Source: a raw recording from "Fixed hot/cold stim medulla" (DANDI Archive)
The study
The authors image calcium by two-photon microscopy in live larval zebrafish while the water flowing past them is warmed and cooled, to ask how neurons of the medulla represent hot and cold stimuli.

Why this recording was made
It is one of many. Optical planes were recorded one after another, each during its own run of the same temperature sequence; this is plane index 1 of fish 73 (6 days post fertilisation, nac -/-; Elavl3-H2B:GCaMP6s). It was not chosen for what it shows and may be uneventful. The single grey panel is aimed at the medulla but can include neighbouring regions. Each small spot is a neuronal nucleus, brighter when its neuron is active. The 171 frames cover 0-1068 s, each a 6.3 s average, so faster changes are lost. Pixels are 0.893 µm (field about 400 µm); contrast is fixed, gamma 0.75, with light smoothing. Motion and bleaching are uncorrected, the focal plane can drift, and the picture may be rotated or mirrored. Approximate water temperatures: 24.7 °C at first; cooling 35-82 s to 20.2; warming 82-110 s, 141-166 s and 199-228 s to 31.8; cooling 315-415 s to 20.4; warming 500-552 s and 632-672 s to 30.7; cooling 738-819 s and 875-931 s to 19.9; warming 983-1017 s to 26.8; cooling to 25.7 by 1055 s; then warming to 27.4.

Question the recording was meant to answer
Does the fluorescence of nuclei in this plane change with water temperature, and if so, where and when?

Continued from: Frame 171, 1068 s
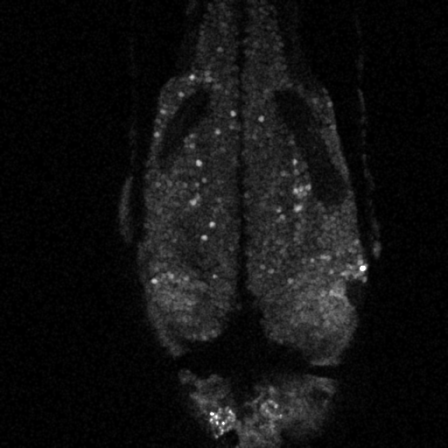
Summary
Neurons across this plane, probably dorsal medulla and perhaps cerebellar granule cells, combine slow temperature-linked activity with brief shared bursts. Thermal afferents probably supply some drive; H2B-GCaMP6s reports it slowly, as nuclear calcium.

Cooling recruited rostral paramedian neurons by 44-50 s, at 402-515 s and at 905-980 s. They stayed active in held cold, with some weakening by 490-503 s, and faded with warming. Dense lateral rostral-lobe neurons, perhaps cerebellar granule cells, rose at 57-94, 358-515 and 792-980 s. They lost about half their response in steady cold after the second cooling, but held through the pause at 819-875 s and through 955 s.

Short bilateral surges, mostly lasting one or two 6.3 s averages, recurred in heat, cooling and nearly steady water: 220, 251, 327, 628, 660, 704, 779, 861, 879 and 1043 s. Larger bursts at 119-126, 534 and 1005 s followed warming from cold, but the 628 s burst, near a steady 25 °C, was comparable in size to the last. Swims could explain all of them, but behaviour was unrecorded. A cluster medial to one neuropil remained active through most of the movie, fluctuating, probably through tonic firing.

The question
Yes for cold, not convincingly for heat. Nuclear fluorescence changes with temperature in the lateral rostral lobes, more strongly in one half, and in rostral paramedian groups in all three coolings. Both faded on rewarming. At about 25 °C the lobe was brighter when reached by cooling than by warming, so thermal history matters as well as temperature. The apparent heat responses at 251 and 678 s are short surges like those in cooling or steady water.

Midbrain outlines at 132, 572 and 1018 s resemble one another and differ most from those at 408 s, with 0 and 1068 s in between, so the focal plane shifted around warming and bursts. The cold responses are not a focal effect: the same cells were silent around 300 and 840 s, when the outlines matched those of 920-970 s. The tissue also slid about 16 µm within the plane, mostly at 240-450 s. Registered single-cell traces are needed to assign individual neurons.

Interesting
1. The medial neuropil-side cluster brightened as bursts collapsed at 132, 540 and 1011-1018 s, when focus also shifted, and at 634 s, when it did not. This could mean release from inhibition or movement feedback. Fairly high confidence in the pattern, low in the cause. Test with volumetric imaging and tail recording, then silence inhibitory neurons or block movement.

2. Rostral paramedian neurons joined the first cooling at about 23-24 °C but later ones only near 21-22 °C. Prior heat may lower their cold threshold temperature. Moderate confidence: 10 of 14 bright sites in the third cooling matched the second and 8 matched the first, but heat delivery and probe lag could differ. Test by tracking the same nuclei during identical cooling from different starting temperatures and holding times.

3. The lateral-lobe cold response was repeatedly stronger in one half. It could be a lateralised input or unequal optical sampling. In another plane of this fish, recorded separately, both sides responded and the other half was slightly stronger, so I favour tilt, with moderate confidence. Test with tilt-corrected volumes in several fish, granule-cell markers and unilateral cooling. Recording fictive swimming under paralysis would separate thermal from motor input.

